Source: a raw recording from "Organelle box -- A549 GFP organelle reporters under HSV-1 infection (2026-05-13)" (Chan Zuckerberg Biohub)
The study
Live A549 human lung adenocarcinoma cells, each well carrying one GFP-tagged organelle marker, were filmed uninfected or infected with mCherry-tagged herpes simplex virus 1 (HSV-1) at MOI 3, so that organelles can be followed with and without infection.

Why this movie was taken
It is one of 9 uninfected control fields (well D3) for the COG8 marker; 15 infected fields come from well C3. Nobody chose it for what it shows. Four panels show one field: top left, GFP-tagged COG8 (Golgi apparatus marker), a maximum projection that may not span the cells' whole depth; top right, label-free phase reconstructed from brightfield, one plane; bottom left, the virus's mCherry channel, one plane, no virus added here; bottom right, Hoechst (DNA), one plane. Spinning-disk confocal, 0.352 µm per pixel. Only 8 frames, every 3 h from 0 to 21 h after virus was added to the infected wells, so cells can move, divide or detach unseen between frames. Fluorescence is reduced in size, with gamma 0.7 and fixed contrast; the brightest parts can saturate. Bleaching, drift and focus are uncorrected. Fields of one well may overlap.

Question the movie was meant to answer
Without virus, do the COG8-marked Golgi, the nuclei, and cell number and shape change over 21 h, and if so how?

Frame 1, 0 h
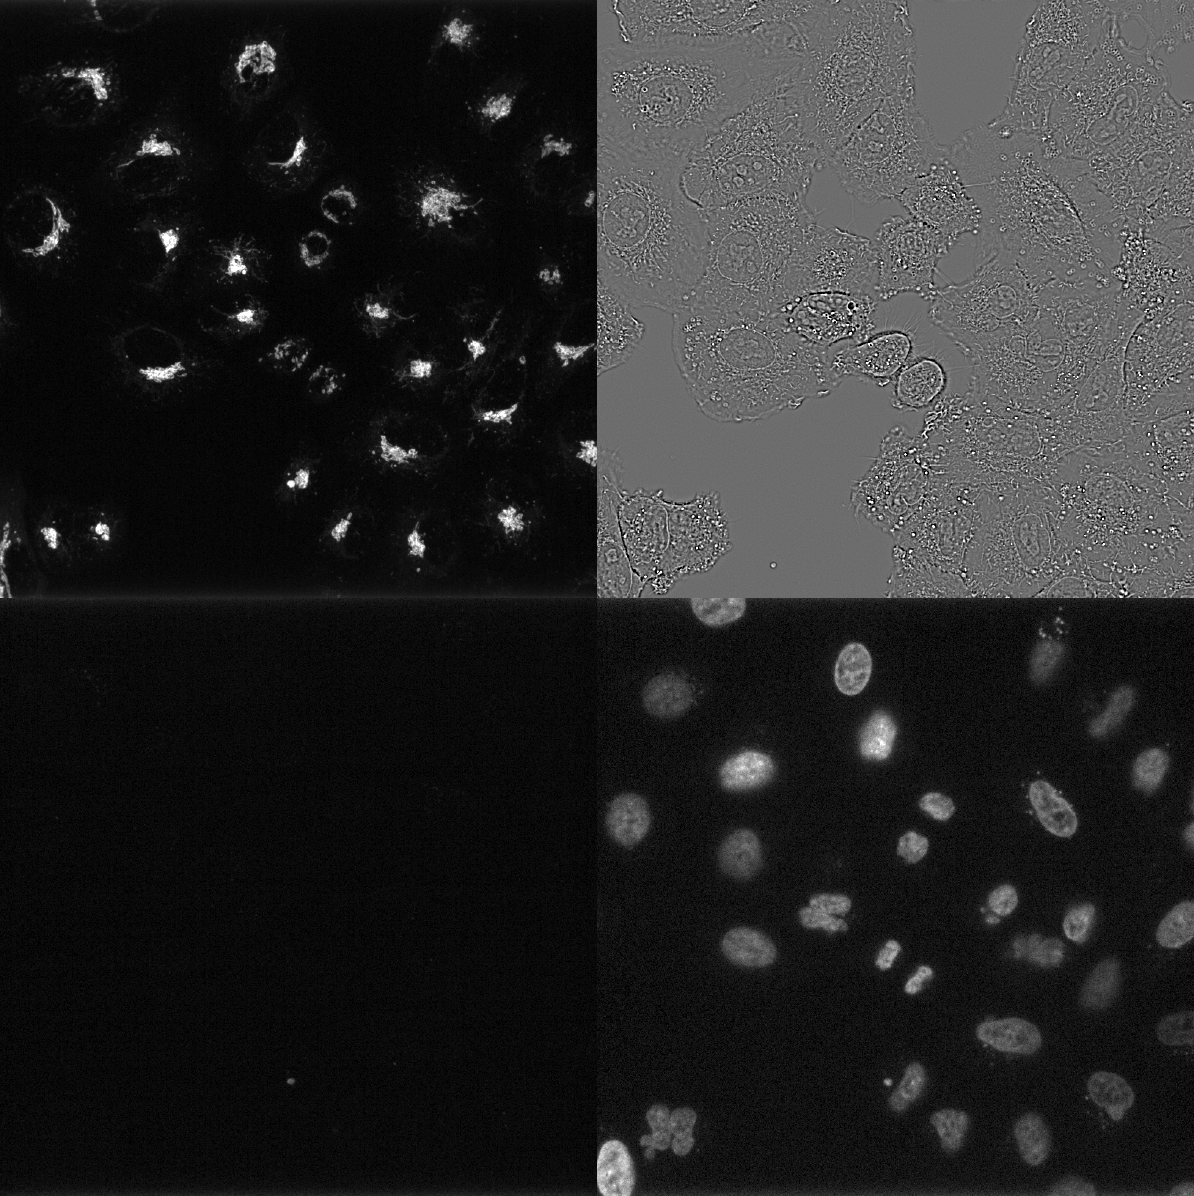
These are A549 lung adenocarcinoma cells, growing as a flat epithelial sheet that still has open gaps. GFP marks COG8, a subunit of the COG complex, which in other work tethers vesicles returning resident enzymes to earlier Golgi cisternae and so supports glycosylation. Microtubules and dynein normally gather Golgi stacks into one ribbon by the centrosome; the ribbon disperses at mitosis and reforms in each daughter. This uninfected well shows how much Golgi and nuclear change arises from ordinary growth, so that HSV-1 effects can be judged against it.

Most cells are in interphase: COG8 forms a single compact patch or crescent against an oval nucleus, with a few thin extensions. The population is also cycling. Near the centre, two rounded, adjoining cells hold small, condensed paired nuclei while COG8 lies in scattered puncta, fitting late mitosis with the Golgi not yet rebuilt. Just above, two neighbours with small nuclei carry COG8 in rings around them, and are probably slightly older daughters reassembling their ribbons. Several nuclei are lobed and one has micronucleus-like bodies, so nuclear irregularity exists without virus, perhaps from faulty earlier divisions. The mCherry channel shows no cellular signal, as expected.

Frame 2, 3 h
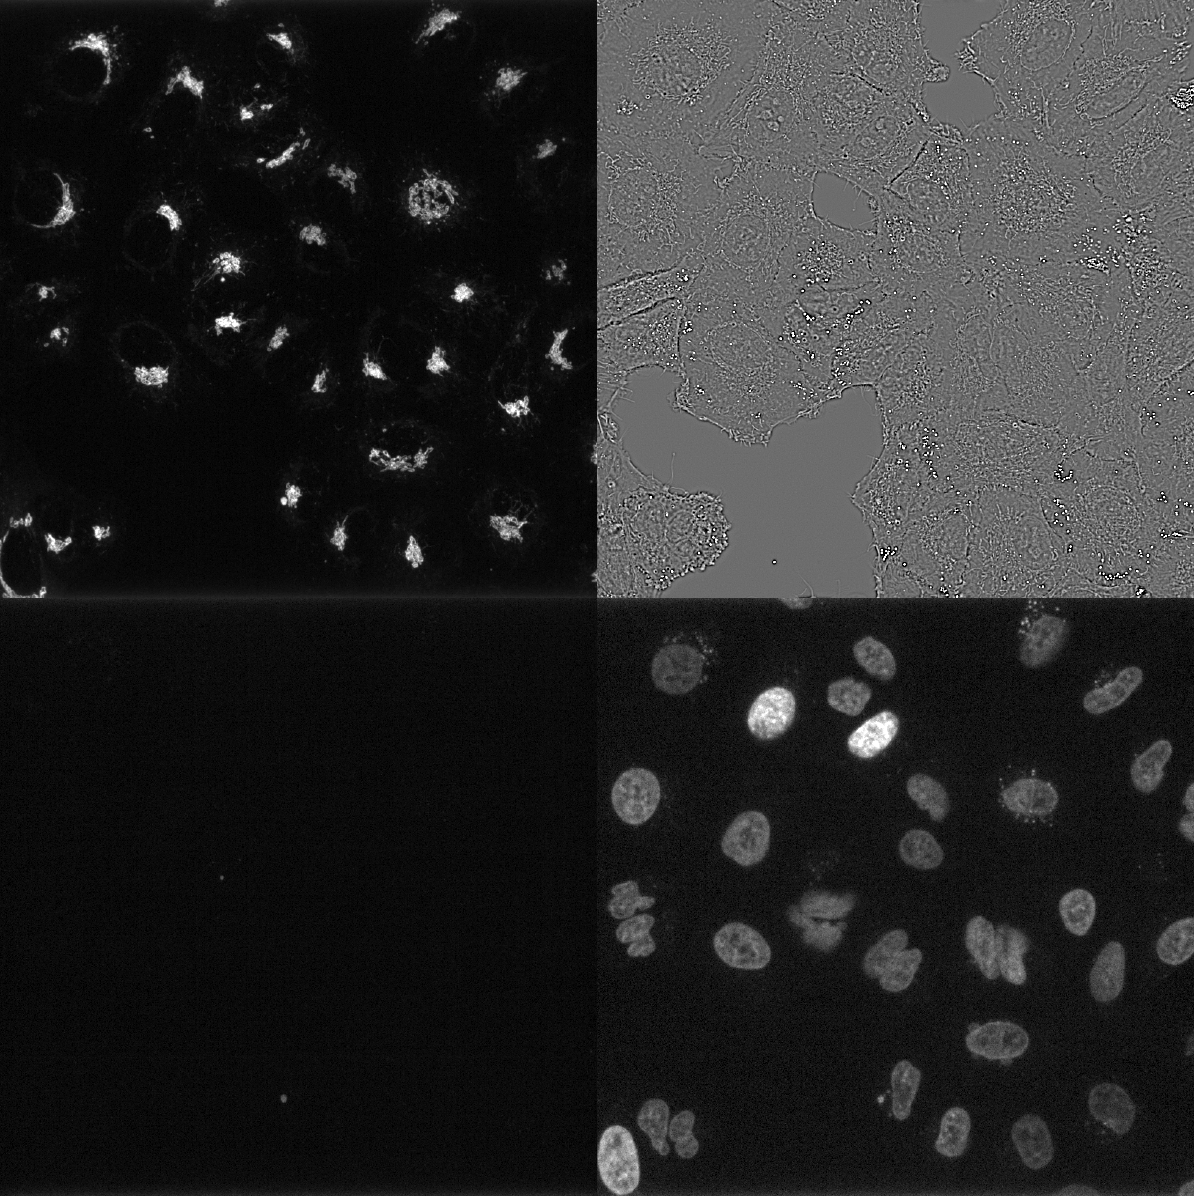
The dividing cells have finished mitosis and rebuilt their Golgi, while the sheet spreads into its gaps. The late mitotic pair has flattened, its nuclei have expanded into lobed, adjoining interphase nuclei, and its COG8 puncta are now one compact patch per daughter. In the pair above, the COG8 rings have drawn in to patches beside larger nuclei, supporting the idea that they were slightly older daughters. Microtubule-based gathering probably drives this, though the frames show only that 3 h suffices.

Near the top, a nucleus that had coarse chromatin under open COG8 loops, as in G2 or early prophase, seems to have been replaced by two smaller nuclei, each with its own COG8. A whole division may have passed unseen, but migration could also explain it.

Elsewhere COG8 stays mostly compact, with exceptions: one cell's Golgi now spreads over its nucleus, whose chromatin is not condensed, and a cell at the lower left has COG8 strung around an intact, Hoechst-bright nucleus. A ring therefore need not mean that mitosis has begun. Two neighbouring nuclei, already bright though blurred at 0 h, now hold over four times the typical Hoechst signal. That is more than replication alone would give, so dye retention, ploidy or focus must contribute. Without virus, the clearest Golgi dispersal so far is cell-cycle-linked and reversible.

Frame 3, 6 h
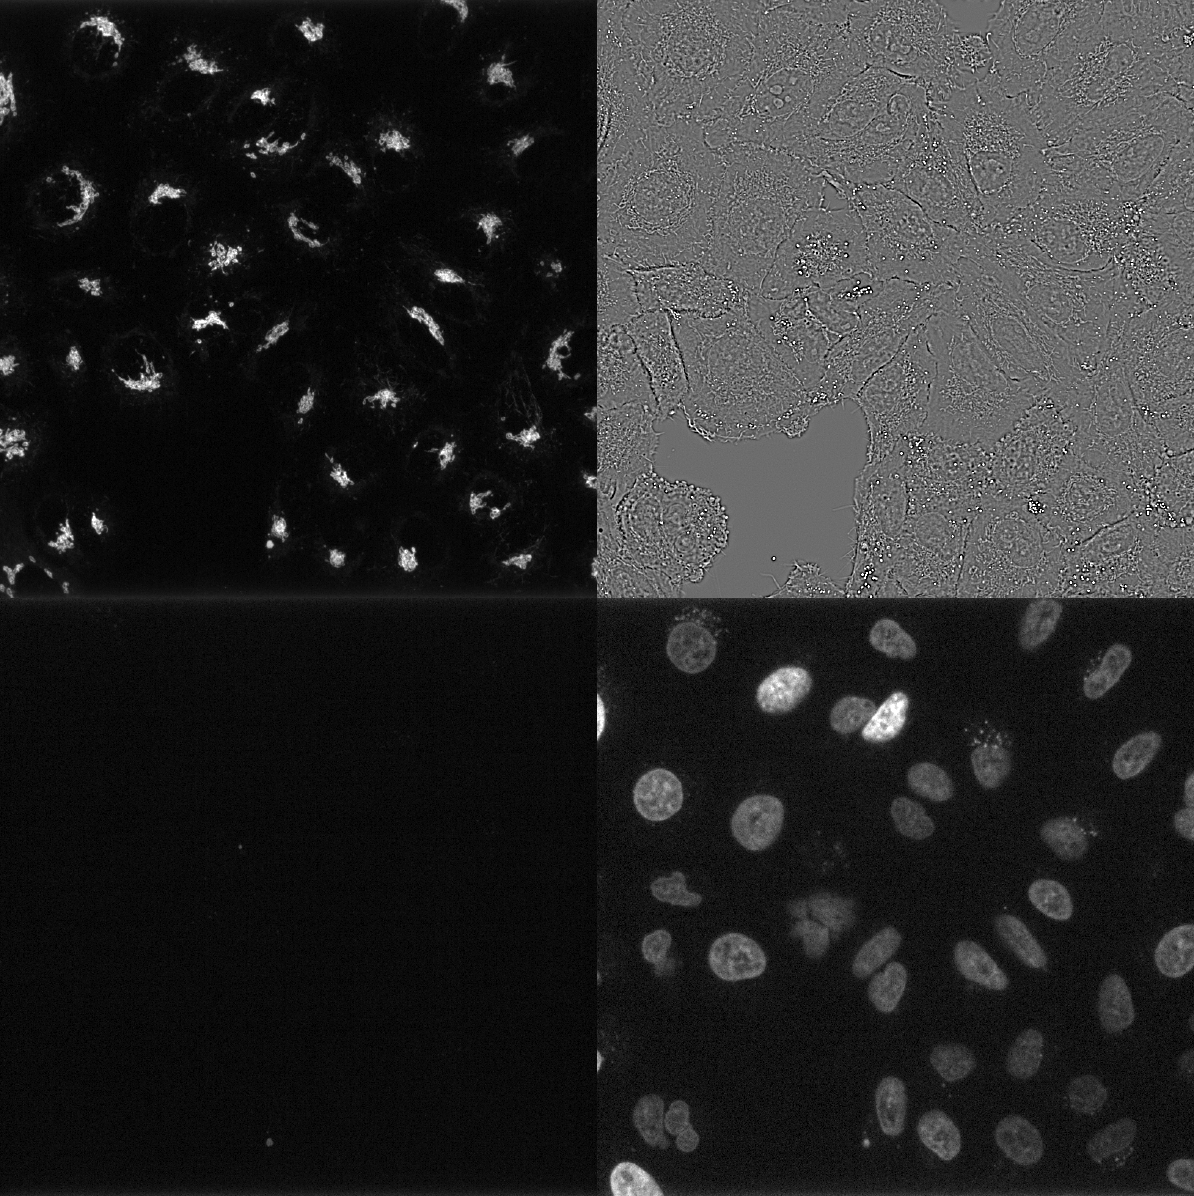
At least two cells have probably divided unseen within 3 h, and their daughters already have interphase nuclei and rebuilt Golgi. The cell whose COG8 covered its nucleus has been replaced by two smaller nuclei, each with a compact COG8 patch. Both have cytoplasmic Hoechst puncta like those that surrounded the earlier nucleus, suggesting shared inheritance. Its spread Golgi may thus have been ribbon loosening before mitosis, as described in G2 elsewhere. Lower down, a large nucleus with a long COG8 band has likewise given way to two dim nuclei, each with its own patch.

The earlier central daughters and a lobed pair at the left have moved apart, and several of these nuclei have become smoother, so some lobing was probably post-mitotic. Meanwhile, spreading cells have closed a small hole and narrowed the large gap. Two neighbouring nuclei remain Hoechst-bright, one now flattened against its neighbour, making transient focus a less likely cause.

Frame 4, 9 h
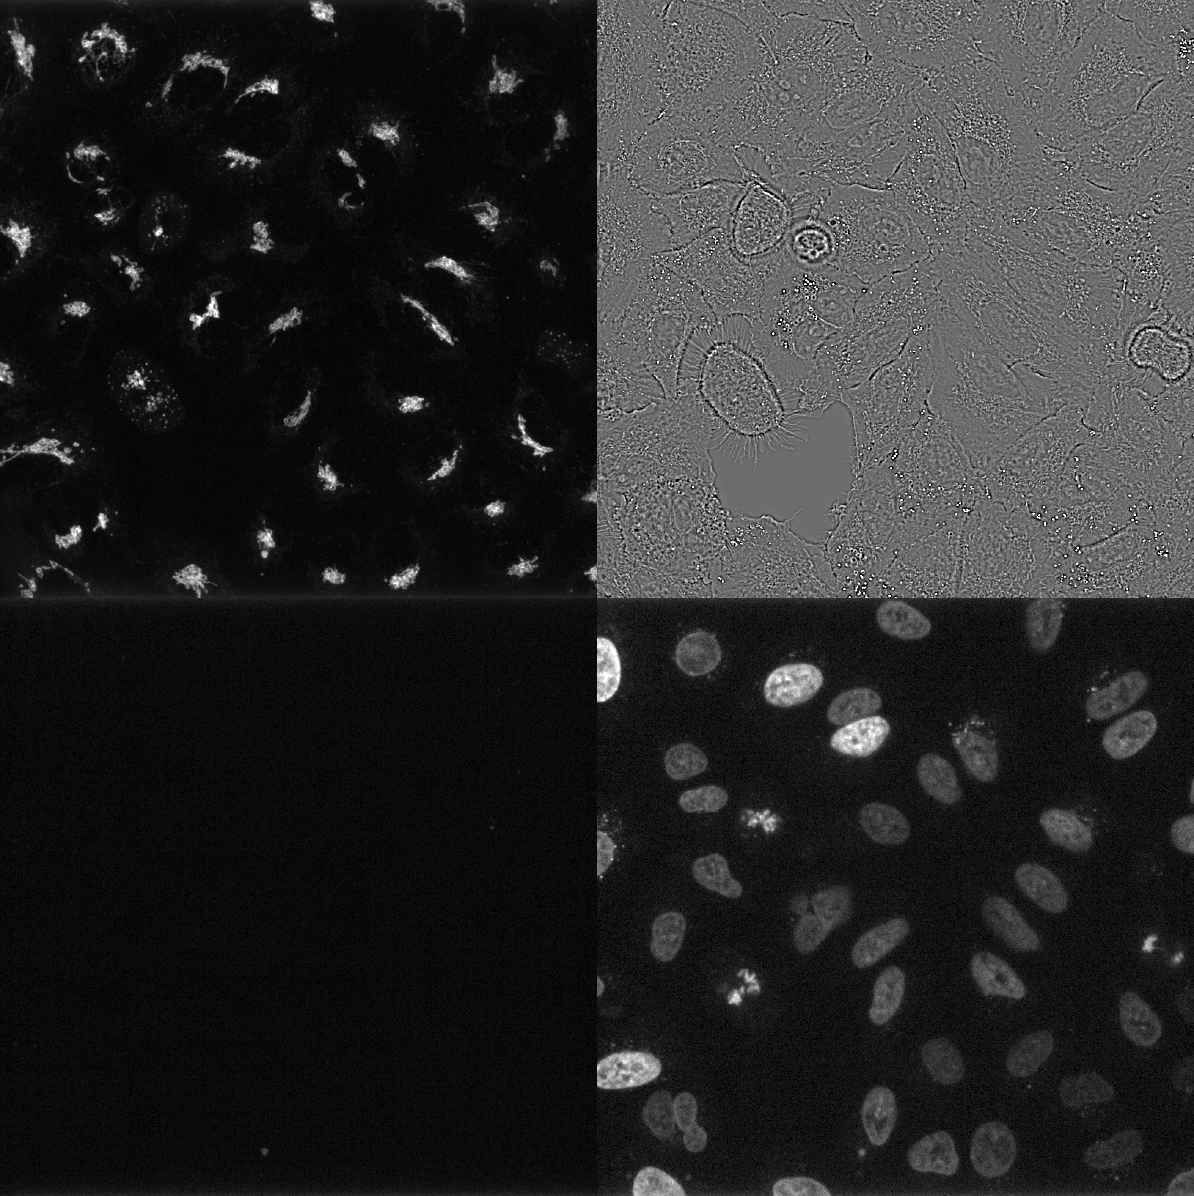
Several cells are in mitosis at once, dismantling the Golgi as they round up. Two of the larger, rounder nuclei left of centre have become irregular clusters of condensed chromosomes, fitting prometaphase. Their COG8, a compact patch in one cell and a spiky crescent in the other at 6 h, is now only partly dispersed. The upper cell keeps one small cluster beside its chromosomes. The lower has two clusters on opposite sides of its chromosomes, perhaps Golgi remnants near the two spindle poles. Both cells also carry scattered puncta and haze, so disassembly is probably incomplete. At the right edge, a third cell is waisted with two separate chromosome masses, fitting late anaphase or telophase; its COG8, probably the open, looped crescent seen there at 6 h, is only faint puncta. Together these suggest progressive vesiculation, although rounding could carry some Golgi beyond the projection.

The prometaphase cell bordering the gap bristles with retraction fibres, which in other work anchor rounded cells and guide their re-spreading. Upper left, a large nucleus with a COG8 crescent around it has been replaced by two smaller ones with their own Golgi, probably another unseen division.

Neighbours have narrowed the gap to less than half its area at 6 h. A small rounded, vesicle-filled body with no evident in-plane nucleus may be a dying cell.

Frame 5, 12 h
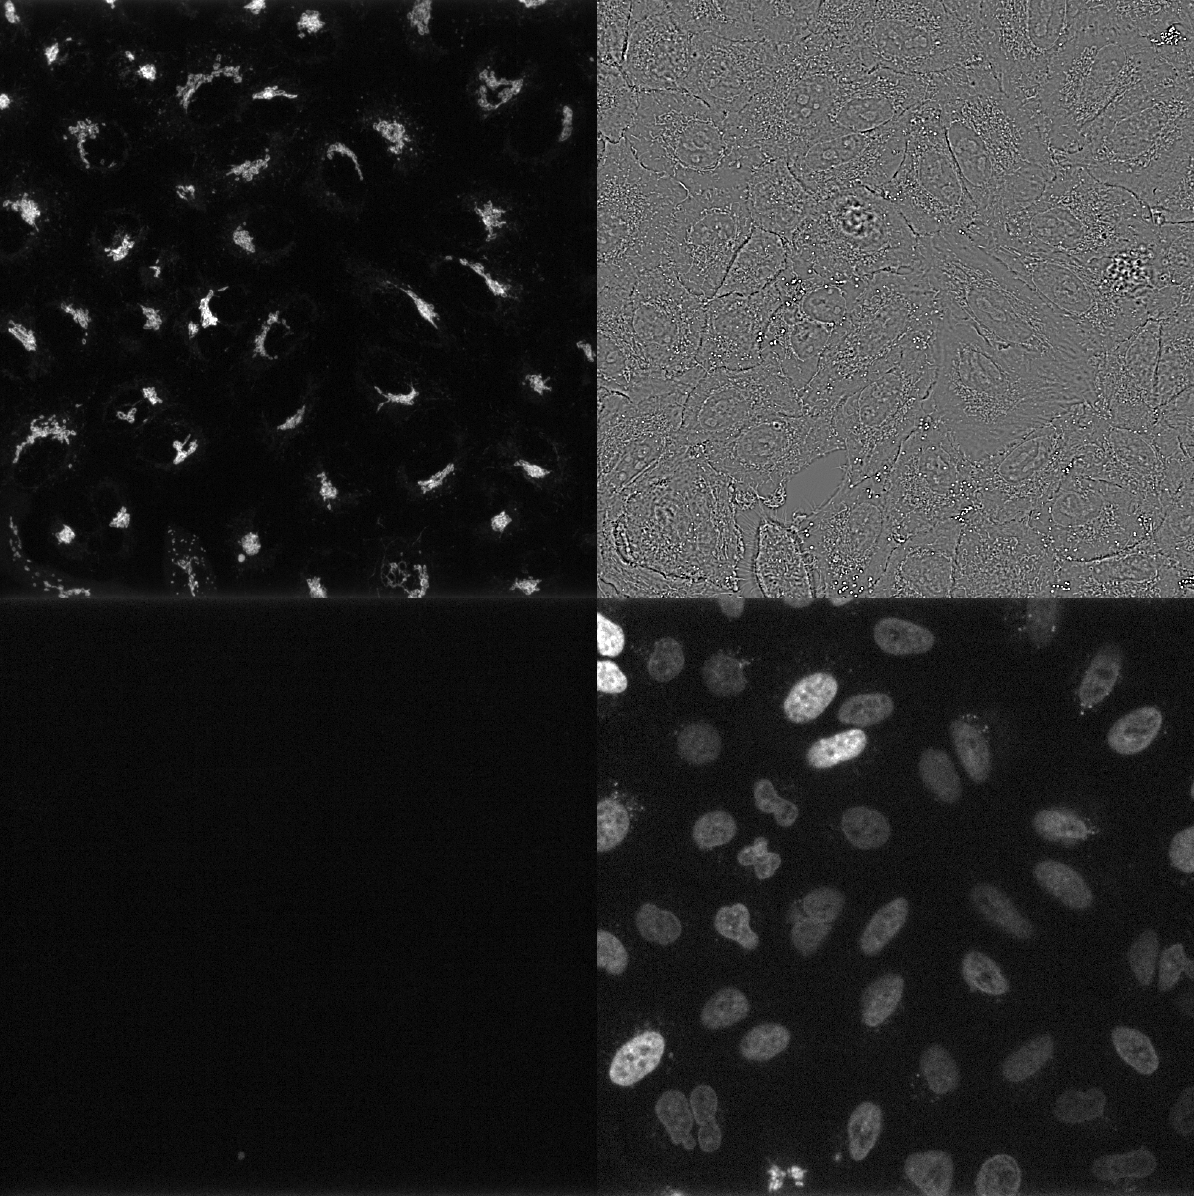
All three cells caught in mitosis at 9 h have produced daughters with interphase nuclei and gathered Golgi. The upper prometaphase cell's daughters have small, deeply lobed nuclei beside small COG8 patches; the lower cell's nuclei are already smooth ovals, with COG8 gathered but still in pieces in one daughter. This difference supports nuclear lobing as partly a post-mitotic stage, although timing of division or chromosome segregation may also differ.

Upper left, the nucleus ringed by COG8 has given way to two, each with compact COG8, probably another unseen division. A Hoechst-bright nucleus at the left edge has probably divided too, giving two bright ones. Brightness that seems to pass to daughters, and persists in others, argues against replication and for a cell-specific difference in dye retention or DNA content.

A cell at the bottom is now in mitosis, held by retraction fibres. Its condensed chromosomes lie in two clumps with a COG8 strand between them, and the rest of its once compact COG8 has become scattered puncta; prometaphase or early anaphase would fit. Near it, another cell's Golgi has opened into a looped network over a nucleus that has not condensed, while the ringed, Hoechst-bright cell at the lower left has COG8 broken into a string of pieces. The gap has shrunk to a remnant as the lower daughters and their neighbours spread into it.

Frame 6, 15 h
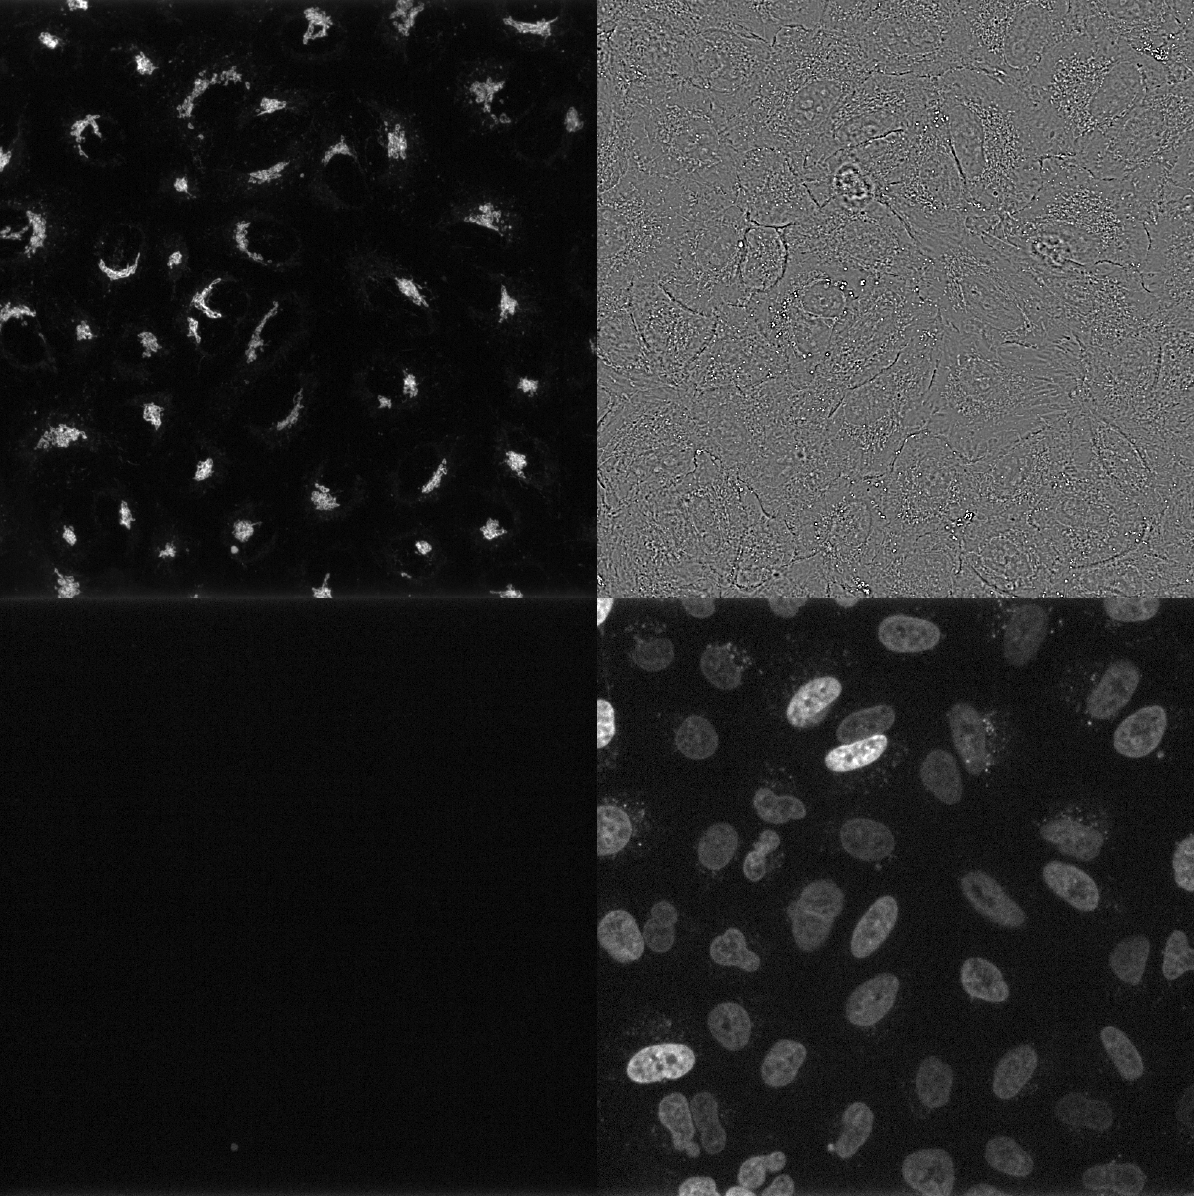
The cell in mitosis at 12 h has divided, and the sheet has sealed its last gap, reaching confluence here. Where its condensed chromosomes lay, there are now clustered, lobed interphase nuclei, and the scattered COG8 has been replaced by a small compact patch beside one of them; how the lobes divide between daughters is unclear at the field edge. Near it, the Golgi that was a looped network is now one patch with a small remnant, whether through division or simple recompaction. No nucleus now looks clearly mitotic.

The lower daughters from 9 h have finished gathering their Golgi: COG8 that was in pieces is now one patch. Their upper counterparts remain lobed, though slightly smoother, and one is still narrow and sharply outlined. Lobing has thus lasted at least 3 h, and less than 6 h has passed since their prometaphase. A neighbouring pair of nuclei at the lower left, however, has stayed lobed since 0 h, so a short post-mitotic stage cannot explain every case; missegregation may explain some. A bean-shaped nucleus at the left became two-lobed while keeping one Golgi patch, so shape also changes without division.

COG8 has spread from patches into perinuclear crescents in two central interphase cells, perhaps through cell flattening or G2 loosening.

